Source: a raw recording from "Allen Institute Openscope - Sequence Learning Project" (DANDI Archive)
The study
Head-fixed mice on a running wheel passively watch three 2 s natural movie clips (A, B, C) while two-photon microscopy images four visual cortical areas at two depths each. Random-order sessions come before and after training on A-B-C, to test whether neurons come to predict a learned sequence.

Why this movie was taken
It is one of many recordings, not chosen for what it shows. Awake female mouse 688426 (153 days; Cux2-CreERT2;Camk2a-tTA;Ai93) has three earlier training sessions on record; this is 62 min into a random-order session. Area LM, 165 µm deep; GCaMP6f in upper-layer excitatory neurons brightens when a cell fires. Left: fluorescence. Right: dF/F against each pixel's median in this clip, 0 to +74%; flickering speckle is noise. 142 frames, about 0.42 s apart (4 raw frames averaged), 59.32 s; 1.19 µm pixels; single plane, motion-corrected, smoothed. Brief events are blurred, and steadily bright cells look dark on the right. Onsets (s), each stimulus 2 s: A 2.8, 10.8, 22.8, 24.8, 56.8; B 0.8, 4.8, 6.8, 18.8, 32.8, 36.8, 42.8, 46.8-52.8 (four in a row), 58.8; C 12.8, 14.8, 38.8; otherwise grey screen. Running: 0-15 s (slowing from 12 s) and 21-39 s; otherwise about still.

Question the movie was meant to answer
Does activity in this field change over the clip, where, and does it relate to the stimuli or running?

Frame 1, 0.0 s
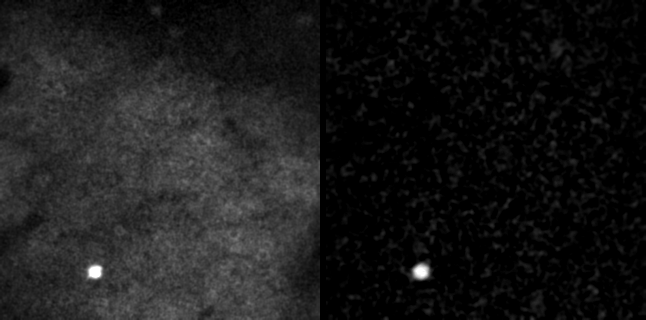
The tissue is layer 2/3 of LM, a higher visual area that receives input from primary visual cortex. Its excitatory neurons carry GCaMP6f: spikes open voltage-gated calcium channels, calcium binds the sensor, and the soma brightens within tens to hundreds of milliseconds, then fades over roughly a second once firing stops. Most of the diffuse glow probably comes from neuropil, the mesh of labelled dendrites and axons, with scattered somata faint within it; the dark patches are probably blood vessels or their shadows. In other work running goes with more activity in V1 but with mixed effects across higher visual areas, some cells rising and others falling (PMC8967903). The random clip order lets responses to A, B and C be separated from any expectation the mouse learned in training.

At this moment the mouse is running and B is still 0.8 s away. One neuron dominates the field: its soma is intensely bright and also stands far above its own median, so it is probably in, or just after, a burst of spikes rather than permanently bright. Its neighbours show little beyond noise, so running is not driving a visible population-wide response here. B cannot have caused this burst; spontaneous, running-related or earlier visual drive remain possible. The soma looks evenly filled, as strong sensor expression that includes the nucleus would produce, although at this brightness a darker nucleus could be hidden.

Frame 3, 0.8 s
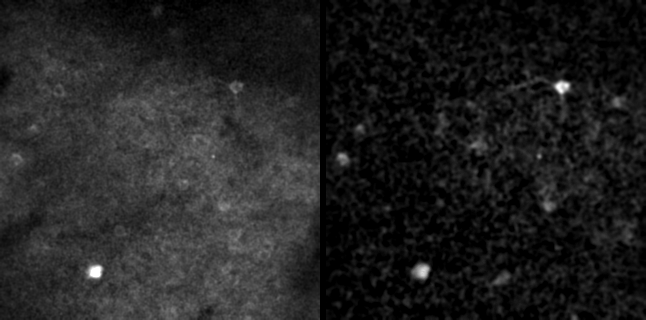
Several neurons have just fired nearly together, as expected if B's onset is driving LM. They were silent at 0.4 s. Now one soma at the edge of the dim region stands far above its median, and a handful of scattered somata brighten more weakly. The diffuse dF/F between them also rises, probably from dendrites and axons sharing the input. The strongest cell lights up as a ring, as expected for cytoplasmic GCaMP6f around a darker nucleus, and its thin processes brighten too, probably as spikes spread back into its dendrites.

This frame may span the first few hundred milliseconds of B, enough for visual input to reach LM and for the sensor to rise. The mouse was already running, so running onset is not the trigger, though a spontaneous synchronous event remains possible until B repeats.

The neuron that was bright before B only fades modestly, so it is probably winding down an earlier burst, perhaps with some spikes continuing.

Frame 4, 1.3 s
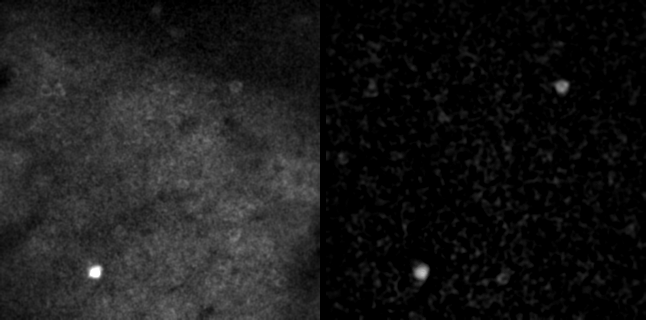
The synchronous firing has already ended while B is still on screen, so the population fired a brief volley rather than a sustained response to the clip. The weaker somata have sunk back to about noise level, and the diffuse dF/F of the neuropil has dropped with them. This fits an onset-locked response followed by adaptation or inhibition, or a moment in the movie that few cells prefer, though a brief spontaneous event would look the same. The mouse is still running, so a change in locomotion does not explain the drop.

The strongest responder has lost much of its signal but still stands out, a fall in keeping with GCaMP6f decay after a short burst. Its processes have faded from view before its soma, probably because their signal was weaker and thin dendrites clear calcium faster.

The neuron that was active before B loses only about a tenth of its dF/F in this step, the rim of the soma falling faster than its centre. That is slow for GCaMP6f after firing stops, so it may still be spiking, or heavily expressed sensor may be slowing calcium clearance; a sensor-filled nucleus, where calcium would lag the cytoplasm, would also explain the slower centre.

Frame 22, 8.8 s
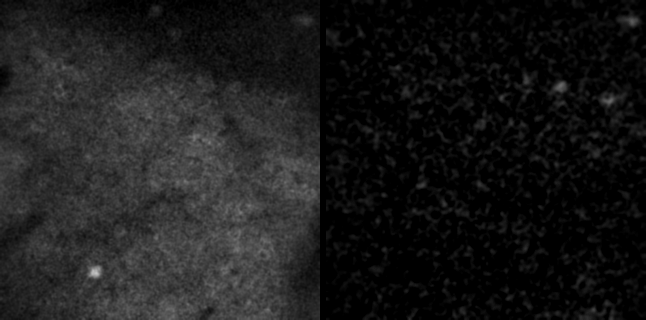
LM keeps firing sparsely, with different neurons active at different moments instead of the opening volley repeating. When B returns at 4.8 s, the strong first responder is silent at 5.0 s, while a ring-shaped soma elsewhere lights up briefly. This weakens my earlier reading of a reliable B-onset response; variable or spontaneous firing, or adaptation, could explain the difference. The first responder barely stirs at 4.2 s, late in A, amid a small diffuse rise, and brightens weakly with a neighbour at 8.8 s, as the third B gives way to grey.

A structure at the far edge of the dim region is a better B candidate. It stands out late in the first B, is near noise during A and early in the second B, then rises weakly at 6.3 s and strongly by 7.6 s. Its timing within the clip varies, so B tuning remains tentative.

The initially bright neuron declines over about 5 s to its own median and then keeps dimming, to less than half its starting brightness by 8.8 s, with no visible rebound across clip changes. Firing that winds down or slow calcium clearance would fit. The mouse runs throughout, so running alone does not set these cells' timing.

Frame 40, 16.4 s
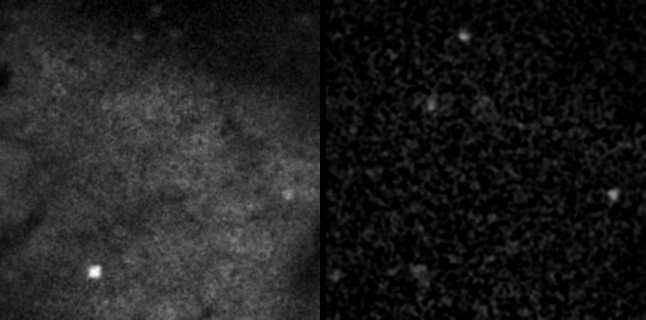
LM keeps passing activity among small, changing sets of neurons, including when the screen is blank. In grey, a ring-shaped soma bursts from 9.3 s and a second joins strongly by 10.1 s without a clip to drive them, so running, internal input or a delayed effect of the preceding B are candidates. About 0.6 s into A, those two are near noise, while two other somata that began to brighten around A's onset are strongly active. They too are near noise by 12.6 s, which makes them tentative A candidates until A repeats. The edge structure I called a B candidate is also active during A, weakening that reading.

A different soma fires strongly at 13.0-13.5 s, as the first C begins, another follows at 13.9 s, and a third is active late in the second C, at 15.6-16.4 s, after running stops. They fire at different moments of C, which does not rule out tuning.

The persistently bright neuron starts to brighten again at about 13 s and peaks near 14.3 s, as the mouse slows and C plays, so either could contribute. Its dF/F first rises as a ring and the centre catches up only in part, as expected if calcium enters the cytoplasm first and a sensor-filled nucleus follows. It is still bright but fading at 16.4 s.

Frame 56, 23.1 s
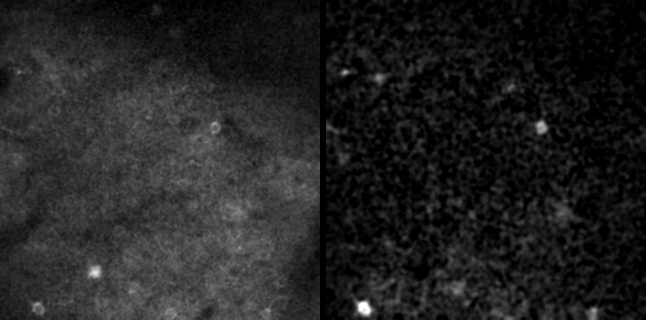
LM falls nearly silent while the mouse stands still before a grey screen, then becomes more active as visual drive and running return. After C, the somata active at 16.4 s sink to about noise level by 17.7 s, and almost nothing fires at 18.5 s. One second into B, two somata brighten weakly; one of them bursts strongly at 20.2 s and the other peaks at 20.6 s. Both are fading at 21.0 s, when two others are strongly active just as B ends and running starts; sensor lag makes late B or pre-movement arousal plausible triggers. During grey at 21.9 s, a soma bursts that also fired as the first C began, which argues against C tuning.

About 0.3 s into A, two ring-shaped somata stand out and diffuse dF/F rises, most strongly in the neuropil toward one side of the field, suggesting shared input. One of the pair is the soma that burst in grey at 9.3 s, so it does not need A. The tissue's fixed structure looks the same in running and stillness, so a focus shift is an unlikely cause.

The persistently bright neuron stays near its median through stillness, adds a brief ring-shaped rise at 20.6 s just before running resumes, then dips below its median by 23.1 s. Together with its earlier decline and recovery, this hints at suppression during running, but its brightness while running at 0 s argues against a simple rule.

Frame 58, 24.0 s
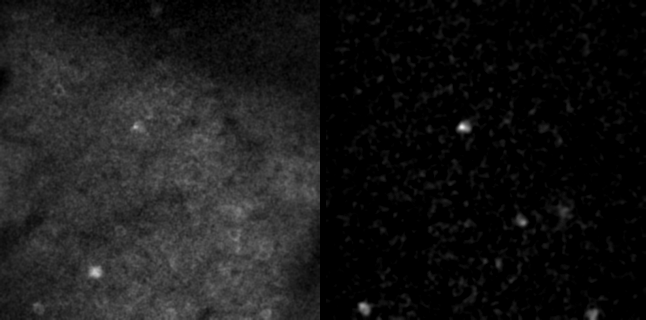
LM passes its activity to a partly new set of neurons within the first 1.2 s of A, so these cells do not follow the clip as one block. At 23.6 s the two early ring-shaped somata still stand out, a weakly active soma flares, and another neuron switches on between it and the upper early responder, with weaker activity elsewhere. By 24.0 s that late neuron remains strong, the flaring soma and one early responder are near noise, and the other early responder is fading. The late neuron was also one of the pair active in the A that began at 10.8 s, which makes it the best A candidate so far, although its partner stays silent this time.

Different preferred moments within A would produce such staggering, with adaptation or inhibition perhaps ending the early bursts, but spontaneous firing while running would too. The near-complete losses in one 0.42 s step are fast but believable for GCaMP6f once spiking stops: other strong somata in this field have lost about two thirds of their signal in one step. Diffuse dF/F drops with them, fitting less shared input. The A starting at 24.8 s can test whether this order repeats.

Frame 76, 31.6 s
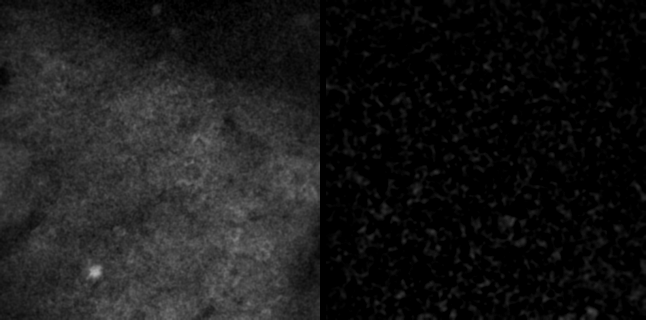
Repeating A reproduces little of the first A's activity pattern. About 0.4 s into the second A, the early pair does not flare together and the best A candidate is silent; instead one ring-shaped soma at the field's edge is strong, while a central soma still fades. That edge soma was also active 0.3-1.2 s into the first A, so it alone repeats visibly. By 26.5 s, with A still playing, almost nothing fires. This weakens a reliable A sequence across the group, although adaptation to the immediate repeat could shrink the responses.

During the grey screen the mouse keeps running but LM stays mostly quiet: one soma is weakly active at 27.8 s, and almost none at 29.0 s, when the neuropil is also at one of its lowest levels. At 29.9-30.3 s a few different somata brighten, one as a ring, and diffuse dF/F rises across the field. At 31.1 s the opening B responder brightens too, and by 31.6 s all have subsided. No clip caused this; a spontaneous or arousal-linked surge is plausible. Running alone therefore does not sustain visible firing. The persistently bright neuron shows no rise above its median.

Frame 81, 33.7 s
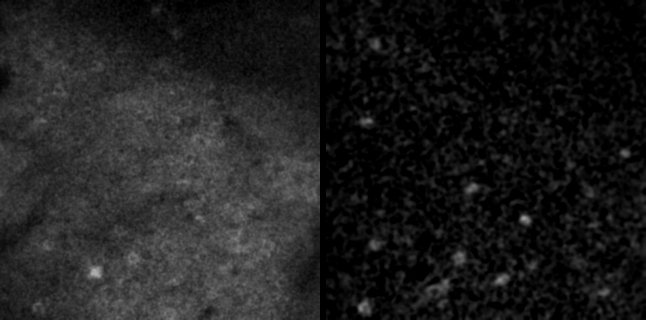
LM moves from near silence to a scattered group of active neurons during B. Before the clip, in grey, one ring-shaped soma beside the dark, probably vascular patch flares at 32.4 s. It is already fading at 32.8 s and near noise by 33.2 s, so B did not trigger it; the same soma was an early responder in A at 23.1 s, so neither clip is required. About 0.4 s into B, a ring-shaped soma near the persistently bright neuron switches on. By 33.7 s it remains active, and roughly ten somata across the field now stand out, mostly weakly, with diffuse dF/F slightly raised.

The mouse was already running, so visual drive is a reasonable explanation, with cells probably recruited by a scene within B or by input building through local circuits. The opening B's volley came at onset and had faded by 0.5 s, so the two B responses differ in timing. Spontaneous activity remains possible: diffuse dF/F rose about as much in grey at 30.3 s. The persistently bright neuron stays near or below its median, showing no clear response to B.

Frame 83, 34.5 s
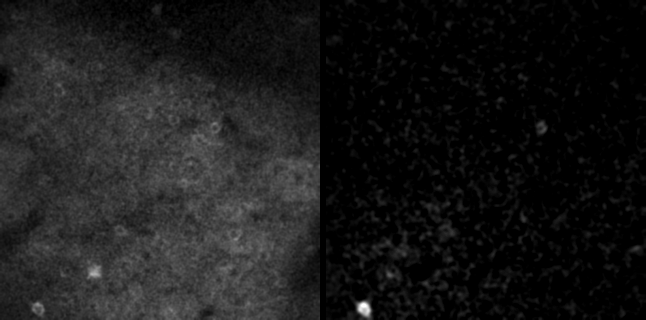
LM narrows from a scattered group to one dominant neuron while B is still playing. The weak responders of 33.7 s are mostly near noise by 34.1 s, when a different soma flares beside one that is fading; by 34.5 s both are near noise too. Meanwhile the ring-shaped soma in the corner beyond the persistently bright neuron, already active at 33.7 s, climbs steadily to become the strongest signal. GCaMP6f rises quickly after a single burst, so this climb suggests it keeps adding spikes. Late B could contain something it prefers, but this is the soma that burst in grey at 9.3 s and early in A at 23.1 s, so B is not its only trigger. All three bursts came while the mouse ran, which makes running or arousal a candidate. The B at 36.8 s can test B tuning.

One weak ring-shaped soma also appears beside the vascular patch, the cell that flared before B, which argues against B-specific drive there.

Diffuse dF/F falls, fitting less shared input, and several other faint rings become easier to see as the surrounding neuropil dims. The tissue's fixed structure shows no sign of a focus change, so the turnover is probably real.

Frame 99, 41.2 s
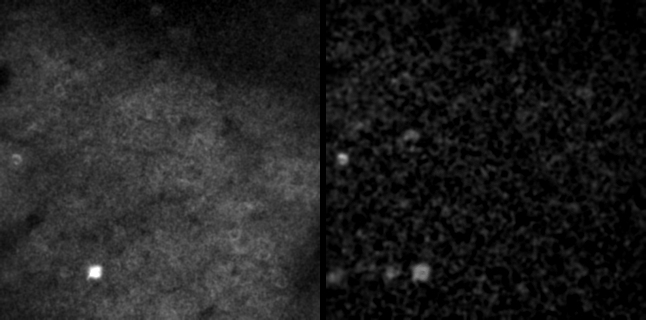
LM fires a cluster of bursts as B gives way to grey, and then its persistently bright neuron takes over. At 34.9 s the corner cell is at its peak while the cell by the vascular patch and a close neighbour of the bright neuron flare strongly; these two are weak or gone by 35.3 s. Late B or its end could drive them. The bright neuron rises as a ring at 35.3 s, dips, and bursts at 36.2 s, still in grey, when thin processes light up for roughly 100 µm, probably dendrites invaded by spikes. B begins only at 36.8 s, so it is not the trigger. The soma stays strong through 37.9 s and then fades gradually as running stops and C plays. Bursting while the mouse runs weakens my earlier hint of running suppression.

The second B brings out a different group. The field-edge soma that fired in both recent As is strong at 37.0-37.9 s, so it is not A-specific, and several somata nearby join at 37.4 s. The corner cell stays near noise through this B, weakening its B tuning. The cell by the vascular patch fires again at 37.4-38.3 s, but its earlier firing in grey and A argues against B specificity.

In stillness, after C gives way to grey, another edge soma, one of the opening volley's members, and a few weaker cells are active at 41.2 s as diffuse dF/F rises. Neither running nor a clip is required, though a delayed response to C's end is possible.

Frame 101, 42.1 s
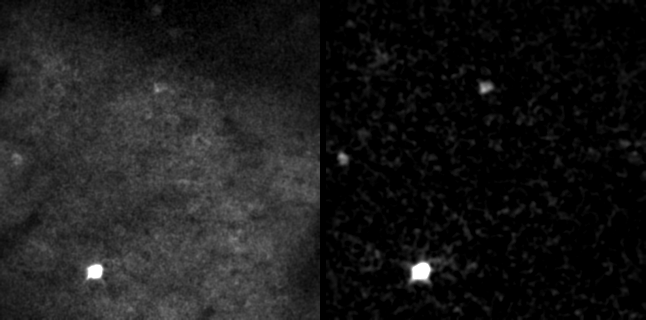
LM's persistently bright neuron fires a strong burst during grey, 0.7 s or more before the next B and with the mouse still. Its soma is modestly above its median at 41.2 s and jumps by 41.7 s, when several thin processes light up for roughly 100 µm. These are probably mostly dendrites, with calcium entering as spikes spread back from the soma. By 42.1 s they have largely faded while the soma stays strong, as expected if thin processes clear calcium faster.

Neither running nor a clip on screen is therefore needed for this cell to burst. A delayed response to C's end is possible, but it showed no such rise at a similar delay after the earlier C pair, so internal drive seems likelier. The large transient also shows that its sensor is not saturated, despite the high baseline.

The burst falls within a brief wider surge: diffuse dF/F is high at 41.2-41.7 s, most of all on the side of the field where the edge soma lies, and drops by 42.1 s. Its size approaches that of the rise at B's onset at 0.8 s, so such surges can occur with a blank screen and a still mouse. The edge soma peaks at 41.7 s and then fades, a soma near the dim region that had fired a second earlier brightens again and persists, and the remaining weak cells fall to noise.

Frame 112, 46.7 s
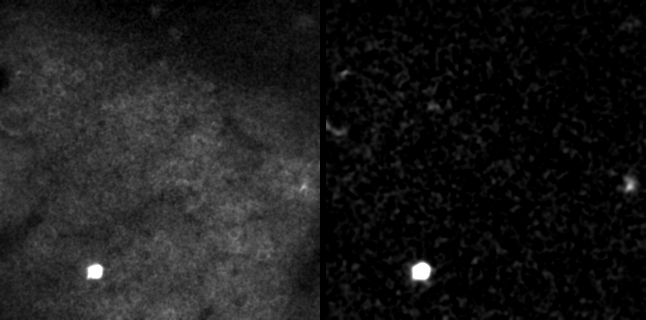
LM's persistently bright neuron winds down its first burst while B plays, then bursts again about when B ends, with the mouse still. Its soma falls to a moderate level by 43.8 s, starts to rise from 44.2 s, and by 45.0 s is again strong, with radiating processes visible. Those fade over the next second or so while the soma stays bright through 46.7 s, repeating the earlier soma-dendrite pattern. The rise begins before B ends, so rhythmic internal drive or late-B input fits better than release from clip-related suppression; the four Bs starting at 46.8 s can help separate them.

Other cells fire briefly and separately. A weak ring-shaped soma appears at 42.9 s, along with the edge soma and the soma near the dim region; this is early enough in B that either its onset or prior activity could be responsible. A close neighbour of the bright neuron fires 1 s into B and is near noise by 44.6 s. It also flared at 34.9 s, as an earlier B ended, and brightened weakly in grey at 41.2 s, so B tuning is tentative at best. A more distant soma joins at 45.0 s and largely fades by 46.7 s, when an edge structure lights up as grey gives way to B. The population is not responding to B as one block.

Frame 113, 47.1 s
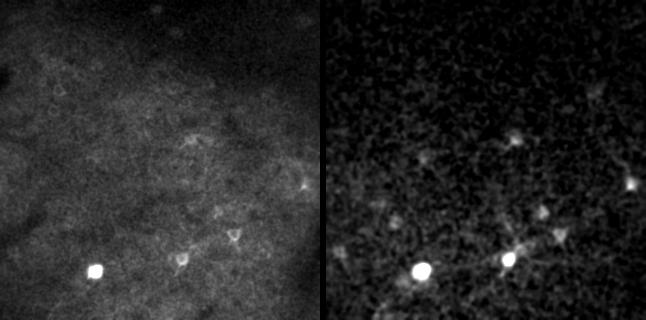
LM fires a scattered volley as B begins, with the mouse still. Within one frame, a ring-shaped soma between the persistently bright neuron and the edge structure goes from silence to strong activity, while roughly half a dozen other somata brighten weakly and diffuse dF/F rises between them, most around the bright neuron and the leading cell. The leading cell's processes light up too, probably dendrites invaded by back-propagating spikes.

B is only about 0.3 s old, so early visual input is a plausible trigger, with shared drive also reaching the neuropil. This revives the onset-response idea from the opening B, and without running neither locomotion nor a running-related focus shift explains it easily. The leading cell is not the opening responder at the dim region's border, however, so membership varies. A smaller diffuse surge also came in grey at 41.2-41.7 s, so a spontaneous volley remains possible until the next three Bs.

The edge structure strengthens, having appeared in the frame around B's onset, so B could have triggered it. The persistently bright neuron stays strong, so B's onset does not visibly suppress it.

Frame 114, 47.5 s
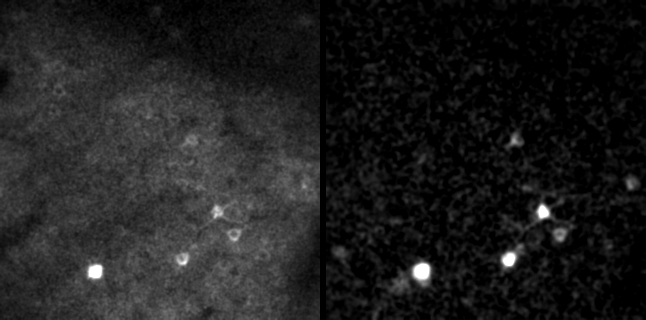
LM's onset volley narrows to a few neurons 0.7 s into B, while one weak participant becomes a strong burster. That soma, above and beyond the volley's leading cell, was only modestly active at 47.1 s; now it is among the strongest signals and its thin processes are visible, probably dendrites invaded by spikes. A rise this large suggests added spikes, perhaps driven by a later moment in B or by local recurrent input. One process runs toward the leading cell, but that does not show that the two are connected.

The leading soma stays strong as most of its processes fade, the soma-dendrite pattern seen before. Two ring-shaped cells persist weakly, whereas the other weak responders and diffuse dF/F drop toward noise, and the edge structure fades sharply. Shared drive therefore probably was brief, as in the opening B, with adaptation or inhibition possible causes. The persistently bright neuron remains strong, so its activity still does not track this volley.

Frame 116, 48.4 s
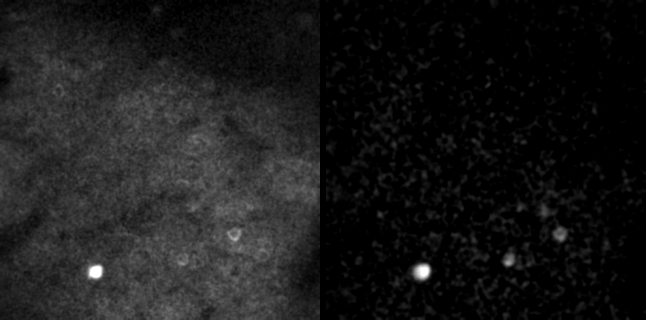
LM winds down its volley while B is still playing, so about 1.6 s into the clip little firing remains visible. The strong burster collapses first: it is weak by 48.0 s and barely above noise at 48.4 s, its processes gone. The leading cell falls more slowly and still shows a faint ring. Both drops are in keeping with GCaMP6f decay after spiking stops, so the second cell's extra burst was probably brief. The upper weak responder and the edge structure are near noise by 48.0 s.

One ring-shaped soma near the burster runs against the trend: it brightens by about half at 48.0 s as the others fall, then fades, suggesting a few late spikes of its own. The volley therefore ends cell by cell, probably through adaptation, inhibition or loss of preferred input.

The persistently bright neuron dims modestly, still the strongest signal, as its burst winds down. The next B, at 48.8 s, will show whether the same group returns.

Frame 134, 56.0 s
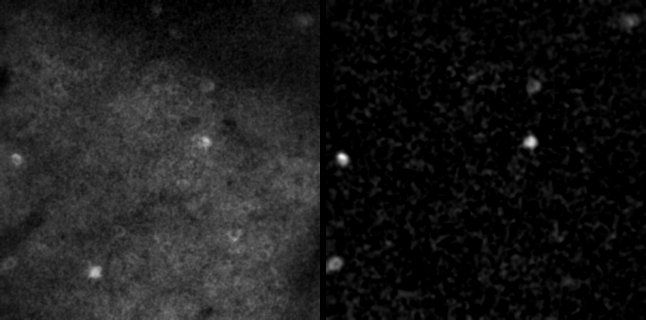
LM does not repeat its volley as B plays three more times to a still mouse. Diffuse activity instead sinks to one of its lowest levels of the clip at 49.2 s, just after the second B starts. At 49.6 s, 0.8 s into that B, the leading cell and burster are near noise, although both were strong 0.7 s into the first, and they stay quiet through the third and fourth. Adaptation could explain this, but so could a spontaneous first volley.

Single cells fire at other moments. The opening volley's edge soma fires late in the second B, at 50.5 s. At 53.0 s, 0.2 s into the fourth, a ring-shaped soma at the dim region's border, beside the opening responder, lights processes for roughly 100 µm, probably dendrites invaded by spikes. The late-firing ring near the burster returns weakly at 53.4 s, the edge structure from the first B flares at 53.8 s, and little remains by 54.7 s. Soon after grey returns, at 55.1-55.5 s, the border and edge somata fire again and a central soma bursts with its processes; the central and edge cells are still strong at 56.0 s, before A. Spontaneous firing or a delayed response to B's end could drive them.

The persistently bright neuron fades to its median by about 52.2 s and continues dimming, with a time constant of about 5 s. Its centre fades more slowly than its rim, so lagging nuclear calcium probably adds to any residual spiking or slow clearance. It shows no new burst, weakening late-B input or release from suppression as its trigger.

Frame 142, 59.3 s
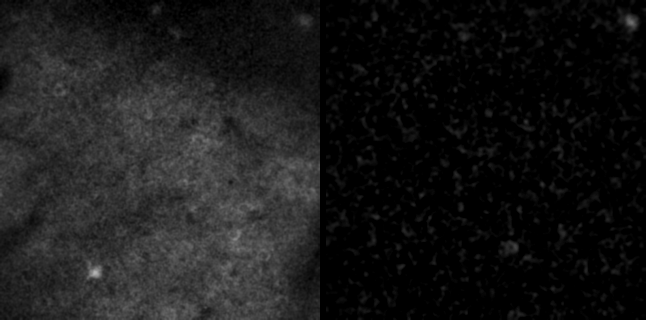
LM neurons fire in separate brief bursts through A, with the mouse still, and are nearly silent soon after B begins. The central and edge somata active in grey fade by 56.4 s, then partly rebrighten 0.4 s into A, when another soma that began brightening around A's onset is also active. Visual input could have recruited them, but their grey firing argues against A specificity. By 58.1 s a different group is active. One soma near the field's edge lights a process for tens of micrometres, probably a dendrite invaded by spikes, and two somata nearer the centre fire with it, one of them strengthening at 58.5 s. The structure at the far edge of the dim region also peaks, further weakening its tentative B preference.

At 59.3 s, about 0.5 s into B, only a faint ring and that fading structure remain. No onset volley appears, so B does not reliably trigger one. Across the clip, activity changes mainly as sparse, shifting bursts in individual cells. Neither clip identity nor running explains it consistently, although the few repeats could miss weak tuning. The persistently bright neuron shows no new burst.

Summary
Excitatory neurons in layer 2/3 of LM combine visual, local and state-related input and fire sparsely; calcium entering with spikes brightens GCaMP6f. Over this minute, activity passed among small, changing groups of cells. Several fired nearly together at 0.8 s, about when B began, and were mostly quiet by 1.3 s. Other cells burst during grey (9.3-10.1, 21.9 s) and during clips (20.2 s in B, 23.1-24.0 s in A, 33.7-34.9 s in B). Near silence occurred in stillness (18.5 s) and also while running (29.0 s). A second B-onset volley came at 47.1 s in stillness and waned by 48.4 s; the next three Bs brought no similar volley. One persistently bright neuron was already high at 0 s, rose again at 14.3 and 20.6 s, burst at 36.2, 41.7 and 45.0 s, then declined to its median by about 52.2 s. Its processes faded before its soma, probably because thin dendrites clear calcium faster.

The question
Partly answered. Activity clearly changes, mainly in scattered individual somata, with the largest sustained changes in the persistently bright neuron (0.0, 36.2-37.9, 41.7-48.4 s). A stimulus link is suggested by the volleys at 0.8 and 47.1 s, but not shown: other B onsets (5.0, 49.6, 53.4, 59.3 s) bring different cells or almost none, and shifting the onset times against the recording produces average neuropil rises as large as those at B in about one shift in six. A diffuse surge also came in grey (41.2-41.7 s). Individual cells cross conditions: one corner soma burst in grey (9.3 s), A (23.1 s) and B (33.7-34.9 s), each time while the mouse ran, and an edge soma fired in both As near 23-25 s but also in B (37.0 s). Running does not explain the whole field, because about as many somata are active per frame in running as in stillness. The tissue's fixed structure matches between the two states, so focus shifts are not the main cause. Too few repeats leave weak tuning or running effects in single cells untested.

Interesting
First, the persistently bright neuron's soma is filled through its centre even when dim, so its nucleus probably holds sensor. New rises appear first as a ring (14.3, 20.6, 35.3 s), while in the decays after 0 and 48 s the centre outlasts the rim, with a time constant near 5 s. Lagging nuclear calcium would explain this, with continued spiking or heavy buffering possible additions. In other work, neurons with virally expressed GCaMP6m in the nucleus show slower calcium signals (PMC9699699). What looks like the same neuron, recorded eight days earlier, also shows ring-shaped rises. Confidence in a nuclear contribution is moderate; targeted electrical recording and post-hoc imaging would test it.

Second, diffuse surges at 0.8, 23.1, 41.2-41.7 and 47.1 s each favour a different part of the field and recruit different cells. Shared input reaching changing local groups could explain this, as could spontaneous events that happen to match a clip. Aberrant epileptiform events are a less likely option: they were seen in one of seven mice of this genotype (PMC5604087). Confidence is low with so few examples; shuffling onset times across the full session would test a stimulus link.

Third, processes light up with some somatic bursts, over roughly 100 µm at 36.2, 41.7 and 53.0 s, and fade sooner. Back-propagating spikes and fast dendritic clearance are probable, though local dendritic events are possible. Faster imaging of soma and dendrite, with somatic recording, would show which starts first.

